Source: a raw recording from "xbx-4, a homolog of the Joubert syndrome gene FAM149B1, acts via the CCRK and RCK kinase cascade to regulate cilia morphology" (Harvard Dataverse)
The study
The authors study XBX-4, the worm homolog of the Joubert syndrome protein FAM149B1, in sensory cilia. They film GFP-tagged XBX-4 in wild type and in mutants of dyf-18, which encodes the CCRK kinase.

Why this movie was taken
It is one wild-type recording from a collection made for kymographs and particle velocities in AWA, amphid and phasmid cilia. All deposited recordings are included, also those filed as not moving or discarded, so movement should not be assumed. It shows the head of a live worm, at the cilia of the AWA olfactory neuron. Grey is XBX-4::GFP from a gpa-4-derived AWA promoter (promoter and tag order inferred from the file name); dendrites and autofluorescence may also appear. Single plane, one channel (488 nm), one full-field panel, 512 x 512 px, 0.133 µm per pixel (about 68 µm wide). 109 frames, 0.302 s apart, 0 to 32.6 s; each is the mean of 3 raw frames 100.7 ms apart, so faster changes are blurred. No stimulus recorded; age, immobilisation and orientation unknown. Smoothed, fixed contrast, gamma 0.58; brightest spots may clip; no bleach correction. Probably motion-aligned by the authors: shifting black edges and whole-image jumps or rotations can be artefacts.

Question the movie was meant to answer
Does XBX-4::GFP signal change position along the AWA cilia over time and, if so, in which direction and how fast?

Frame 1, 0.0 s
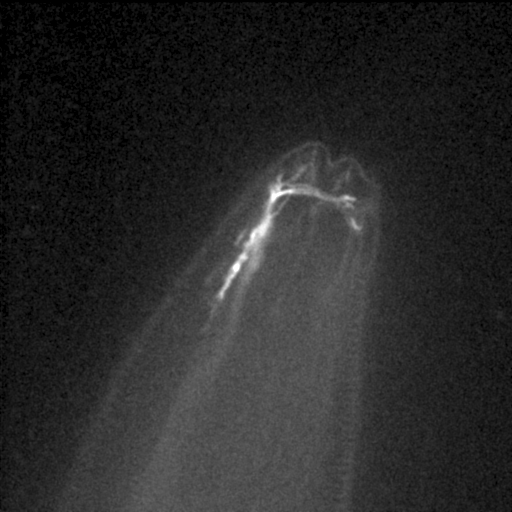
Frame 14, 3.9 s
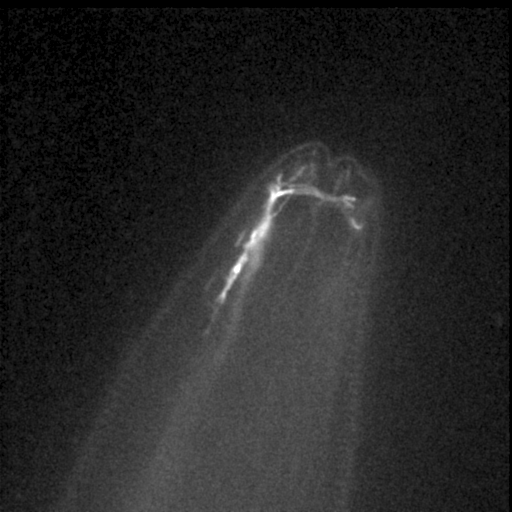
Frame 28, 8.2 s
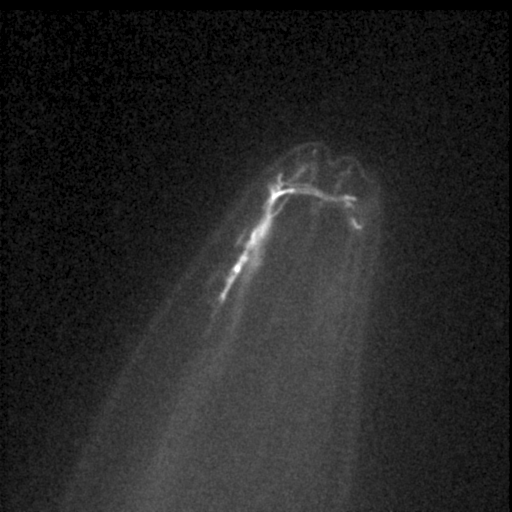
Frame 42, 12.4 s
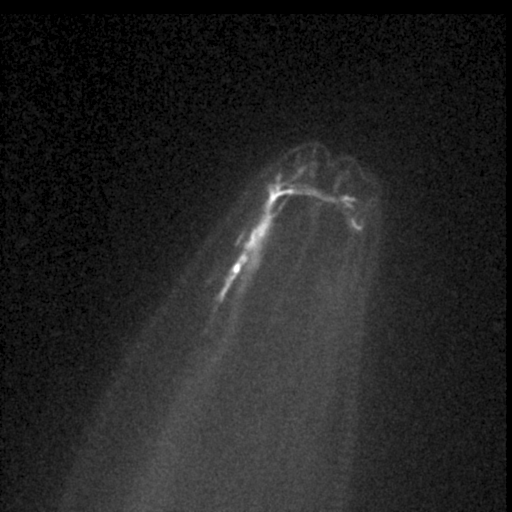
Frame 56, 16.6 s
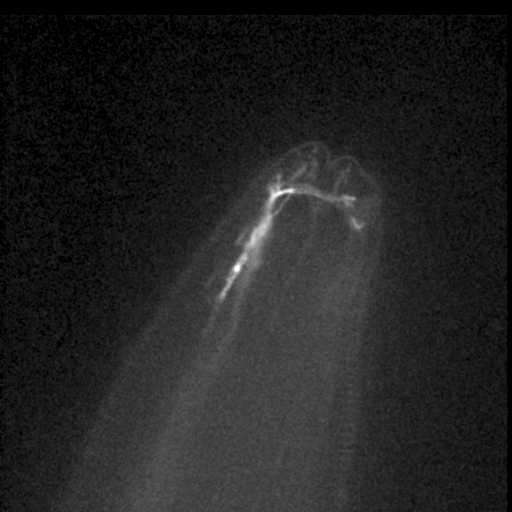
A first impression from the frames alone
XBX-4 behaviour changes partway along the stretch: beaded and static behind, smooth with forward motion ahead. The bright stretch is about 15 µm long, while a published AWA stalk bleach covered only about 2.5 µm (PMC11593760, as cited in the notes). Its rear is beaded and shows no directed stream, whereas directed motion is detected only in the front and bend. The change could mark the ciliary base, with the rear being a large XBX-4-rich periciliary or distal dendritic region. If so, most visible XBX-4 would sit outside the cilium proper. The uneven bright background in the rear could alternatively hide the same transport.

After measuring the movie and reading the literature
Protein seen streaming only in front part
In this worm nerve ending a labelled ciliary protein visibly streams forward only in the thin front bend, while the wider part and beaded strand behind it show no stream of similar strength, much as expected near the base of a cilium.

Three things limit this finding. No marker identifies the compartments, so the ciliary base cannot be located here. Weak transport in the rear is not excluded. And motion does not begin where the reader placed the change.

What is seen in this animal is narrow but firm. XBX-4::GFP moves forward in the bend in 6 of 6 time blocks, while the beaded rear (3/6), wide middle (4/6), neck (3/6) and the arc beyond the bend (3/6) show no significant direction. The signal survives all 12 analysis settings. Trains as bright as those in the bend, added to the rear before tracking and with its sway, are recovered 5 of 5 times; half as bright, 0 of 5. So background does not hide equal-strength transport, but could hide half-strength transport. In the wide middle and neck even half-strength trains would show. The motion boundary is therefore near (270,206), up to about 6.7 µm ahead of the bead boundary.

The beaded rear is also not simply the back half of one process. A fainter limb lies beside it and the two converge on the wide part. I first took the rear's sideways sway as a sign of a loose strand; that is withdrawn, because the blurred limb and left cuticle move with it.

In other movies, forward motion appears in the front in 4 of 5, and a quiet region behind is shown at matched sensitivity in 3 of 5: wild-type 048 and two dyf-18 mutants. Wild-type 071 is partly testable and 070 is not. Against a simple reading, the smooth stalk of 048 moves little and motion is strongest past its bend, with one base window at z 3.8. Both mutant dendrites show a slight forward bias, far below that expected for transport as strong as in front. The strand itself is seen in no other opened movie.

The best explanation, inferred, is the usual change from periciliary region to cilium, with the beaded strand probably outside the axoneme and equally likely to be a base branch or something else. Single-plane imaging may make out-of-focus cilium look quiet; three-frame averaging cannot make the contrast by itself.

The nearest paper opened, PMC11593760, reports OSM-6 movement confined to the AWA stalk, and base branches on IFT loss; motors elsewhere pause at the base and speed up on entry. The deposit was made to measure XBX-4 movement in cilia; its paper could not be opened. What may be new is only one strand in one animal.

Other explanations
1. Beaded rear is distal dendrite/large periciliary region (first reader), 0.3. For: bright, behind the moving part; after correction it sways with the neighbouring tissue, so sway no longer separates it. Against: a second fainter limb runs on backward to about (175,400), while the bright strand ends near (218,300) with a thin tail. The blurred limb could instead be tissue or the other AWA.
2. Rear carries the same transport but hidden: about 0.05 at equal amplitude (recovered 5/5), about 0.25 at half amplitude or less (0/5 recovered).
3. Backward-running ciliary branch, 0.2. For: wt_048 has a fine process running back from its fork; published OSM-6 movement is very rare in thin AWA branches. Against: it joins the wide part behind the moving bend.
4. Contrast produced by projection, averaging, focus or alignment, 0.1. Single plane, so no projection, but out-of-plane parts of the cilium can look quiet. Three-frame averaging blurs 1.4 µm/s by about 0.4 µm, too little to erase it, and acts equally on all segments. Alignment is tightest in the arc (SD 0.06 px) and loosest in the rear; pre-tracking injection shows this cost does not hide equal-amplitude trains.

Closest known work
Nearest: PMC11593760 (opened at matched passages): tagged OSM-6 moves only in the AWA primary stalk and very rarely in thin branches; ectopic branches emanate from the AWA periciliary compartment on IFT loss; about 2.5 µm stalk bleached. Same: movement confined to one part, branches at base. Differs: OSM-6; branches on IFT loss. Left as new: at most a bead-filled, XBX-4-rich strand in one wild-type animal.
PMC11043347 (opened): kinesin-II diffuses in dendrite and periciliary compartment, pauses at the base, then speeds up after the transition zone. Differs: phasmid, motors, single molecules.
PMC6624019 (opened): branches from the AWA periciliary compartment in tub-1 mutants.
PMC9391949 (opened): caption marks AWA 'dendritic branches'; figure not seen, genotype not determined.
PMC13126320 (opened): xbx-4 behaviour; no XBX-4 movement in passages read.

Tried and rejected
Sway as evidence that the strand is loose: rejected, shared by neighbouring limb and cuticle. Negative rear asymmetry as retrograde transport: rejected, weakens with wider integration and is 3/6 by blocks. Lag correlation in the rear: no forward peak. First velocity scan of the rear: dominated by near-zero speeds. z scores from 8-20 frame permutations ignore slow correlations, so block counts were added. Wt_070: base blocks 2/11 forward (t -2.8), but trains at its own signal strength are not recovered there, so it counts neither way; wt_071 middle 2/8 (t -1.9), also insensitive. Dyf-18 dendrites: slight forward bias, 9/12 blocks in each (t 2.2-2.3), A 0.04-0.09 against at least 0.34 expected at the strength of the front signal; weak dendritic movement or residual motion is not excluded.

